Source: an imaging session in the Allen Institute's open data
# Strong gratings turn down nine in ten interneurons in upper visual cortex, and their speed sets the recovery

A strong image might be expected to recruit the inhibitory neurons of visual cortex. In this mouse it mostly did the reverse. Nine in ten imaged interneurons were more active in front of an empty grey screen than in front of fast, high-contrast moving stripes. Only about one in eighteen responded more as contrast rose. Most of those needed slow motion, while a small, deeper group was excited at every speed.

The suppressed cells also kept a trace of what had just been shown. After a fast grating they sprang back at once. After a slow one they dipped briefly, rippled at about five cycles a second, and stayed down for at least another second. The state of the inhibitory network during a blank interval therefore depended on the speed of a pattern that was no longer there.

## The circuit and the experiment

Other work divides cortical interneurons into a few families. Parvalbumin cells inhibit the cell bodies of excitatory neurons. Somatostatin cells inhibit dendrites and also inhibit other interneurons. VIP cells mainly inhibit somatostatin cells, while Lamp5 and Sncg cells are concentrated near the cortical surface. Because these families inhibit each other, a stimulus that excites one can silence another.

Here the calcium indicator jGCaMP8s was targeted to all inhibitory neurons of a six-month-old male mouse, so the families were seen together but could not be told apart. Eight planes in primary visual cortex, each 400 µm across and 32 to 310 µm deep, were imaged about 11 times a second. They held 477 cells, not counting duplicates and very faint profiles.

The mouse had no task. It watched 1,093 gratings, presumably filling the screen, that drifted in eight directions. Each was shown for two seconds and followed by one second of grey. Two 14-minute blocks varied contrast from 5 to 80% at a drift rate of 1 Hz. Two others varied drift rate from 1 to 15 Hz at 80% contrast. Six minutes of grey divided the session in half. The mouse moved on its disc 44% of the time, mostly in short, slow bouts. The logged stimulus times ran 20 seconds early, and all times here allow for this. The absolute angles of the gratings are inferred from their numbering.

Activity is given as a percentage of each cell's fluorescence during the long grey period, and changes are in points on that scale. Fluorescence follows firing only roughly, so these are not spike rates.

## Strong gratings suppress most of the network

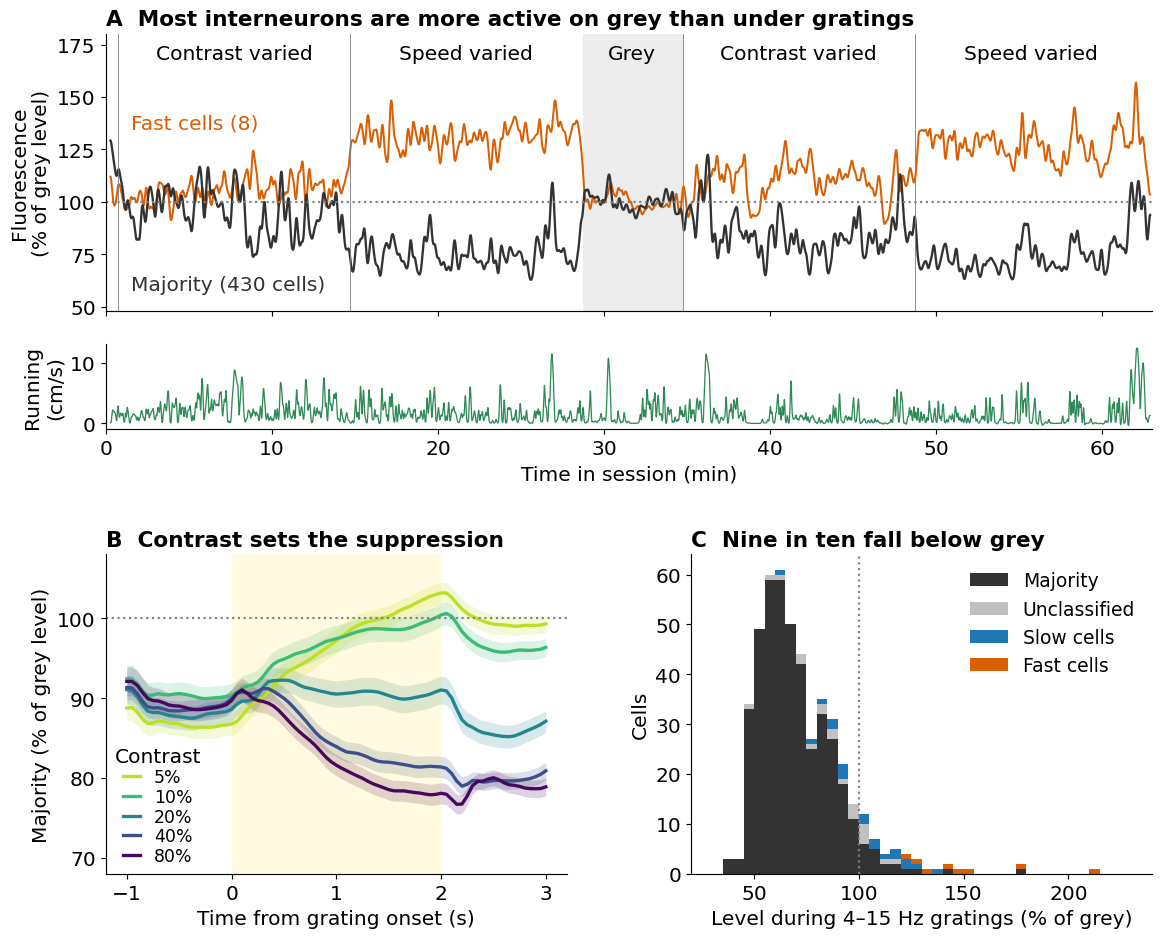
During the last second of gratings drifting at 4 to 15 Hz, 433 of the 477 cells (91%) were below their grey level, and the median cell was at 67%. Compared with blank trials scattered among the gratings, 414 cells were significantly lower and 23 higher. The median was 65 to 71% at every depth except the most superficial, in layer 1, where it was 80%.

Suppression grew with contrast in 430 cells, called the majority below. Only 27 cells showed the opposite trend, and none showed either trend when contrasts were shuffled. The majority sat at about 100, 99, 90, 82 and 79% of grey as contrast doubled from 5 to 80% (panel B; yellow shading marks the grating). When the gratings stopped for the long pause, these cells climbed from 70 to 99% in two seconds and then stayed near that level for six minutes.

Movement does not explain this. The median cell fell to 61% when the mouse was still and to 72% when it ran, each compared with grey in the same state. Neither does slow drift, since the value was 66% in the block before the grey period and 69% in the last block. It was 73% without any correction for the glow of surrounding axons and dendrites. That glow dimmed too, to 79%, which suggests that inhibitory processes in general were quieter. The fall began too quickly to be darkening by blood flow.

The extent is the surprise. With nearly the same gratings, VIP cells are known to be suppressed at high contrast while somatostatin cells in layer 4 are excited (Millman and colleagues, 2020). But among molecularly identified interneurons shown smaller, briefer gratings, responsive parvalbumin and somatostatin cells were almost all excited, and only Sncg cells were uniformly suppressed (Bugeon and colleagues, 2022). VIP and Sncg cells are unlikely to make up 90% of this sample.

A plausible mechanism is that a large pattern damps the whole local network, so that interneurons lose the excitation that sustains them on grey. Enlarging a stimulus is known to reduce both the excitation and the inhibition that cortical cells receive (Ozeki and colleagues, 2009; Adesnik, 2017), although that comparison is with smaller stimuli, not with grey. Two things could inflate the fraction. The excited cells were dimmer than the rest, so more of them may have been missed. The screen may also have fallen mainly on the suppressive surrounds of these cells' receptive fields, although 80 cells did follow the individual cycles of a 2 Hz grating.

## Faint gratings release most cells and excite some

The rise during faint gratings looks like excitation, but much of it is recovery from earlier, stronger gratings. At 5% contrast the median cell was only about one point from its level on blank trials. By 20% contrast, roughly half the cells were significantly below that level. The network thus tips into suppression between 10 and 20% contrast.

At least one cell in ten was truly excited by the faintest gratings. Cells that responded to 5 and 10% contrast in one block stood 17 to 28 points above blank trials in the other. Most belonged to the majority, so weak input probably excites them before suppression sets in. VIP cells behave this way, but these cells showed no clear preference for front-to-back motion, unlike those of Millman and colleagues.

There was only a hint of a preferred orientation. At 5% contrast one diagonal raised the majority by 19 points, against 10 for other directions. But those trials happened to start 8 points lower and ended at nearly the same level. Allowing for starting level and running left an advantage of 6 ± 2 points, clear in only one block and absent at 10% contrast.

## The excited minority divides into slow cells and fast cells

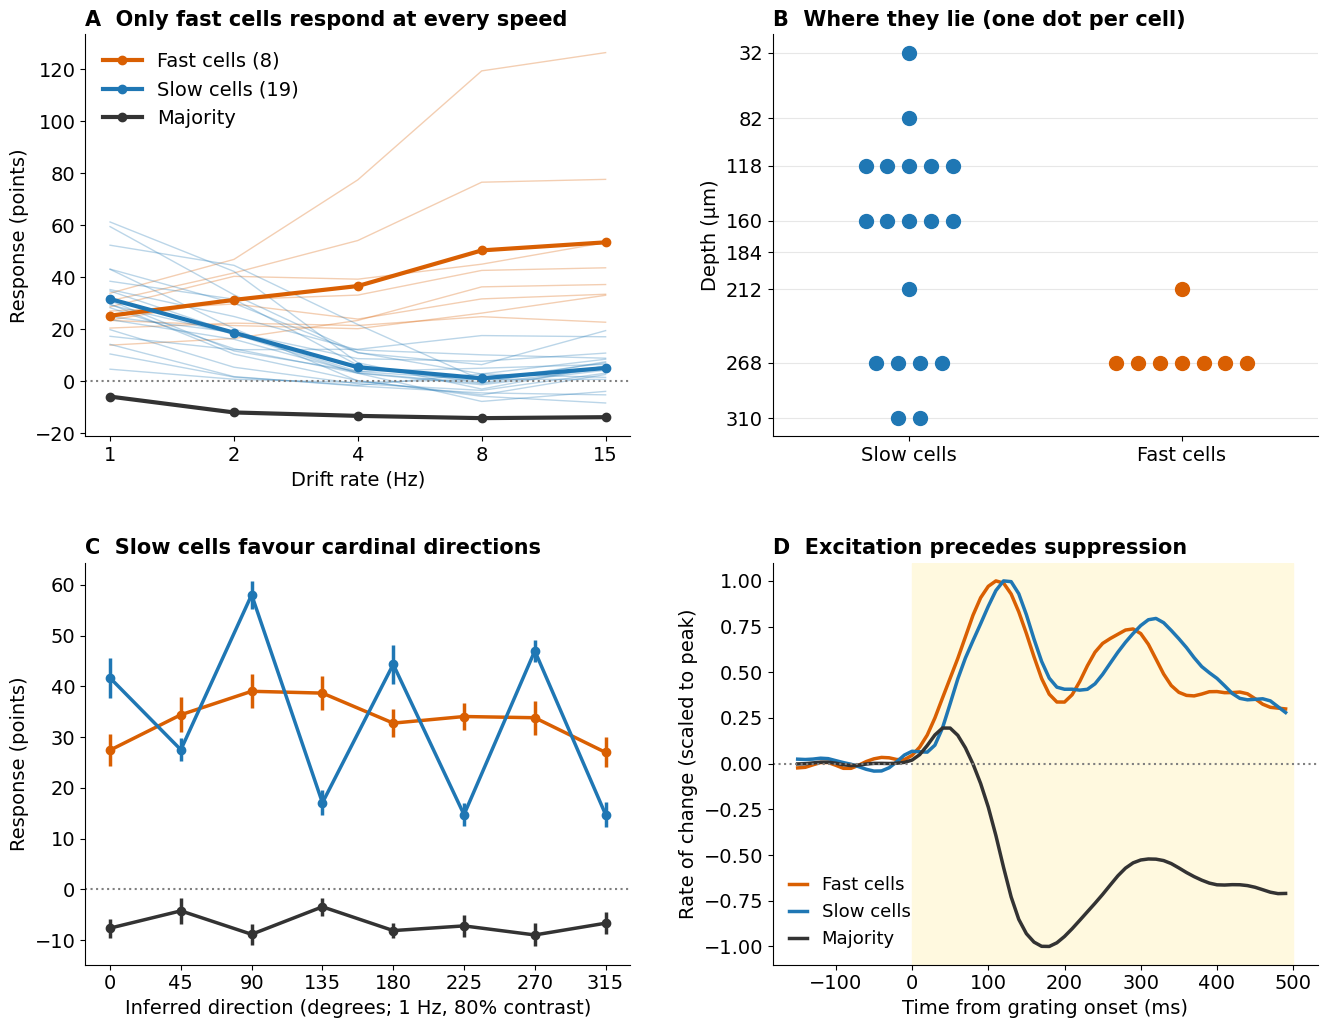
The 27 cells that preferred high contrast had similar contrast curves but differed over speed. Nineteen slow cells rose by 32 points at 1 Hz, 19 at 2 Hz and 6 or less at higher rates, and all preferred slow drift in both speed blocks. Eight fast cells were excited at every speed, by an average of 25 points at 1 Hz and 53 at 15 Hz. Five of them clearly preferred fast drift, two strongly so, while three responded about equally throughout.

The groups also differed in two ways that played no part in defining them. The first was depth. Seven fast cells lay at 268 µm and one at 212 µm, with none at 310 µm or among the 286 cells above 200 µm. Slow cells were scattered from the top plane to the bottom one.

The second was orientation. Slow cells responded two and a half times as strongly to horizontal and vertical gratings as to diagonal ones, 48 points against 19. Eighteen of the nineteen showed this bias in each half of the session. Fast cells gave 33 points to both.

The fast cells behaved as a team. Their trial-to-trial fluctuations correlated at 0.51 with each other and at −0.03 with the majority, once running was allowed for. The strongest reached 215% of its grey level during fast gratings. Their exact response sizes are uncertain because they were dim cells in a dimming background, but six of the eight clearly rose even without background correction.

Excitation by large, high-contrast gratings is the known signature of somatostatin cells, so both groups may be somatostatin subtypes. The deep, weakly tuned fast cells could also be parvalbumin cells. Each group may pool a different set of excitatory neurons, one favouring slow, upright or level contours and the other responding to almost any moving edge.

## Excitation comes first and suppression about 60 ms later

When a high-contrast grating appeared, the fast cells reached half their peak rate of rise at about 60 ms and the slow cells at about 70 ms (panel D above). The majority first gave a small upward kick, peaking near 50 ms, and then reached half their peak rate of fall at 120 ms. The kick was nearly absent down to 160 µm and largest at 212 µm. It was stronger in the surrounding glow, so part of it may come from neighbouring processes. These times are averages over 653 onsets, and all could be shifted together by about 50 ms.

The sequence fits a first volley of excitation, followed by a slower process that turns the network down. The excited interneurons are obvious candidates for that process. They rise before the majority fall, and the horizontal and vertical gratings that slow cells prefer pushed the majority 2.7 ± 1.0 points lower than diagonals did.

Two results go against this reading. Across repeats of the same grating, a larger response in either excited group did not reliably predict deeper suppression; correlations ranged from −0.13 to 0.09. The slow cells also barely responded to the fast gratings that suppressed most. These 27 cells may belong to a larger, unseen pool that imposes the suppression, or the majority may simply be losing its excitatory input.

## Recovery depends on the speed of the grating that has gone

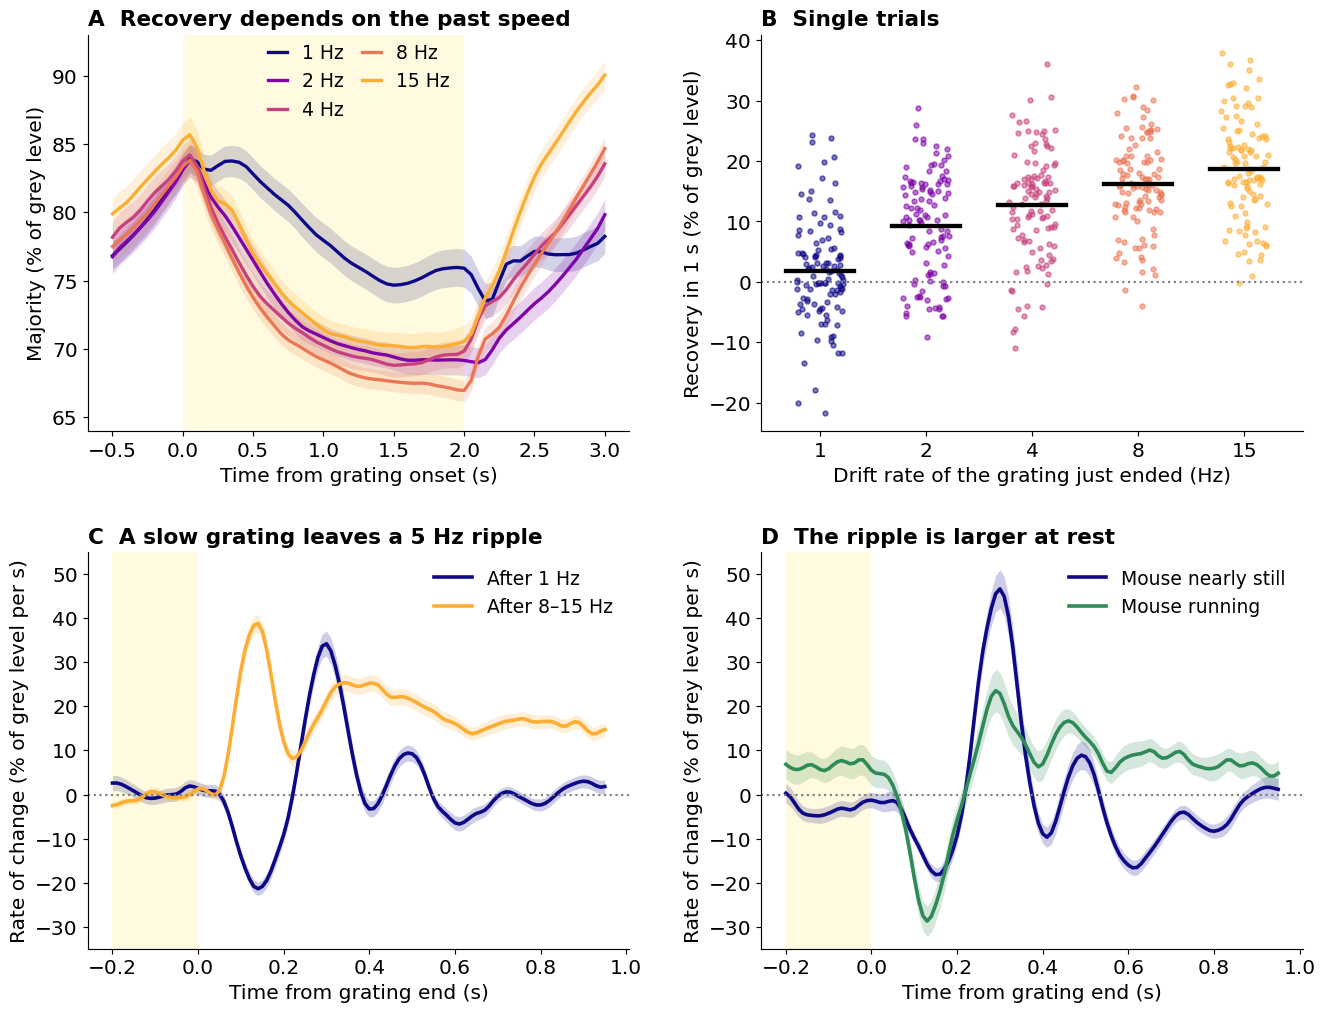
Every grating was followed by the same grey screen, but the majority did not treat these intervals alike. In the second after gratings of 1, 2, 4, 8 and 15 Hz, they recovered 2, 9, 13, 16 and 19 points. They rose after 99% of 15 Hz gratings but after only 55% of 1 Hz gratings, little better than a coin toss.

This is not simply a bigger rebound from deeper suppression. Gratings from 2 to 15 Hz all left the cells at 67 to 70% of grey, yet recovery doubled across that range. The 1 Hz grating suppressed least but left the cells lowest a second later, at 78%, against 89% after 15 Hz. From a matched starting level, 368 of the 430 cells recovered significantly further after 15 Hz than after 1 Hz, and seven did the reverse.

The difference held at every depth and in both speed blocks. It was largest with the mouse still (27 points against 0) and less than half as large when it ran (14 against 3). On six occasions a blank trial happened to follow a strong 1 Hz grating. The cells then stayed flat for a second and regained their grey level about three seconds after the grating ended.

Continued firing by the slow cells is an unlikely cause. They were back at their grey level by the end of the interval, and the size of their response did not predict recovery on that trial (correlation 0.01). One guess lies earlier in the visual pathway. A slow grating holds each patch of retina light or dark for half a second, long enough to leave a patterned after-effect, so its removal is itself a stimulus. A fast grating would average out and leave little behind. Alternatively, slow gratings may supply some excitation whose loss masks the recovery, since the cells fell by about four points after faint 1 Hz gratings ended.

## The end of a slow grating sets off a 5 Hz ripple

The first moments after a grating were opposite in sign for slow and fast motion (panel C above). At 0.14 seconds after an 8 or 15 Hz grating, the majority were rising at their fastest. At the same moment after a strong 1 Hz grating, they were falling at their fastest, and half of the cells showed a significant dip. Surges followed at 0.30 and 0.49 seconds, with a faint third near 0.72 seconds. These swings were small, moving the average by about three points at most. The dip followed 1 Hz gratings of every contrast, whereas clear surges needed 40% or more.

This rhythm of about 5 Hz is not an echo of the 1 Hz stimulus. Its timing was repeatable: across the four blocks, the first surge fell between 0.29 and 0.32 seconds and the second between 0.48 and 0.50. Both surges stood about twice as high above their neighbouring troughs when the mouse was nearly still through the interval as when it ran (panel D), which argues against a locomotion artefact.

Electrical recordings in mouse visual cortex show 5 Hz oscillations that outlast a stimulus by up to a second, accompany reduced firing and are larger in immobile animals (Gao and colleagues, 2021). Those arise mainly once a stimulus is familiar, and this mouse's earlier exposure is unknown. The ripple may be the same rhythm, seen in the interneurons. A guess is that the abrupt pause after a slow grating triggers rebound bursts in the loop between thalamus and cortex. Whether the ripple helps to delay recovery is open, since running reduced both the ripple and the gap between speeds.

## A few deeper cells escape from fast gratings

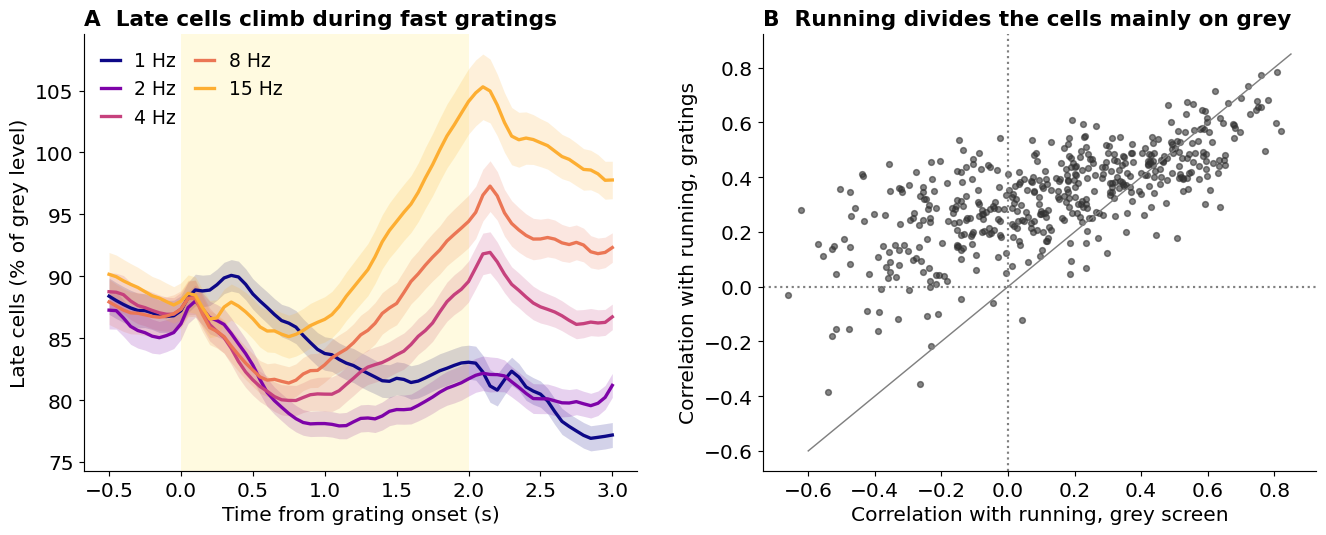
Another 27 cells, none of them slow or fast cells, turned around in mid-stimulus. During 15 Hz gratings they reached a low point at about 0.75 seconds and then climbed by 16 points, peaking just after the grating ended. The climb was about half as large at 4 Hz and absent at 1 Hz. All but one of these late cells lay at 160 µm or deeper. Of 31 candidates seen in the first speed block, 29 climbed again in the second. The surrounding tissue showed no such rise. The climb was halved, but still present, when the mouse was still.

Eight late cells responded best to 20% contrast, compared with five of 248 other majority cells at those depths. One explanation is that the visual pathway adapts to a fast grating until it acts like a weaker one, which some of these cells prefer. Excitatory synapses that strengthen with repeated use would be another.

Two individual cells fitted no visual pattern. One in layer 1 gave large bursts during the first eight minutes and almost none afterwards. A small one at 160 µm produced just two five-second plateaus in the hour, each about three and a half times its usual brightness. Their causes are unknown.

## Under gratings the cells move together, and on grey they go their own ways

Pairs of majority cells had an average correlation of 0.45 during gratings, even with the mean response to each grating removed. On the grey screen this fell to 0.13, although the mouse moved about as much. Allowing for running and the preceding grating narrowed the gap to about 0.30 against 0.15.

Running changed its effect too (panel B above). On grey, 35% of cells tended to fall when the mouse ran, and each cell's relation to running repeated between the two halves of that period (correlation 0.84). Across the grating blocks only 4% fell with running, or 6 to 19% in stretches as short as the grey period. The cells kept roughly the same rank order, but most shifted towards a positive relation. The start of a run raised the majority by 8 points during gratings and by 3 on grey.

The change did not require suppression. At 5% contrast the correlation was already 0.36 and only 7% of cells fell with running. Blank trials within the grating blocks resembled the long grey period, at 0.18 and 30%.

Other work has shown that visual input changes how running affects interneurons (Dipoppa and colleagues, 2018). A plausible reading here is that even a faint grating supplies a shared input whose effect varies with the animal's state. Without that common influence, each cell's own sensitivity to behavioural state shows through. Arousal was not measured separately from running.

## What this session adds

In this one mouse, the upper-layer inhibitory network ran high on an empty screen and was turned down by contrast. Stimulus speed determined which few cells were excited, which escaped late, and how quickly the rest recovered. A one-second grey interval was therefore not a neutral baseline for these cells. Their molecular identities, and whether excitatory neurons were suppressed along with them, remain open.

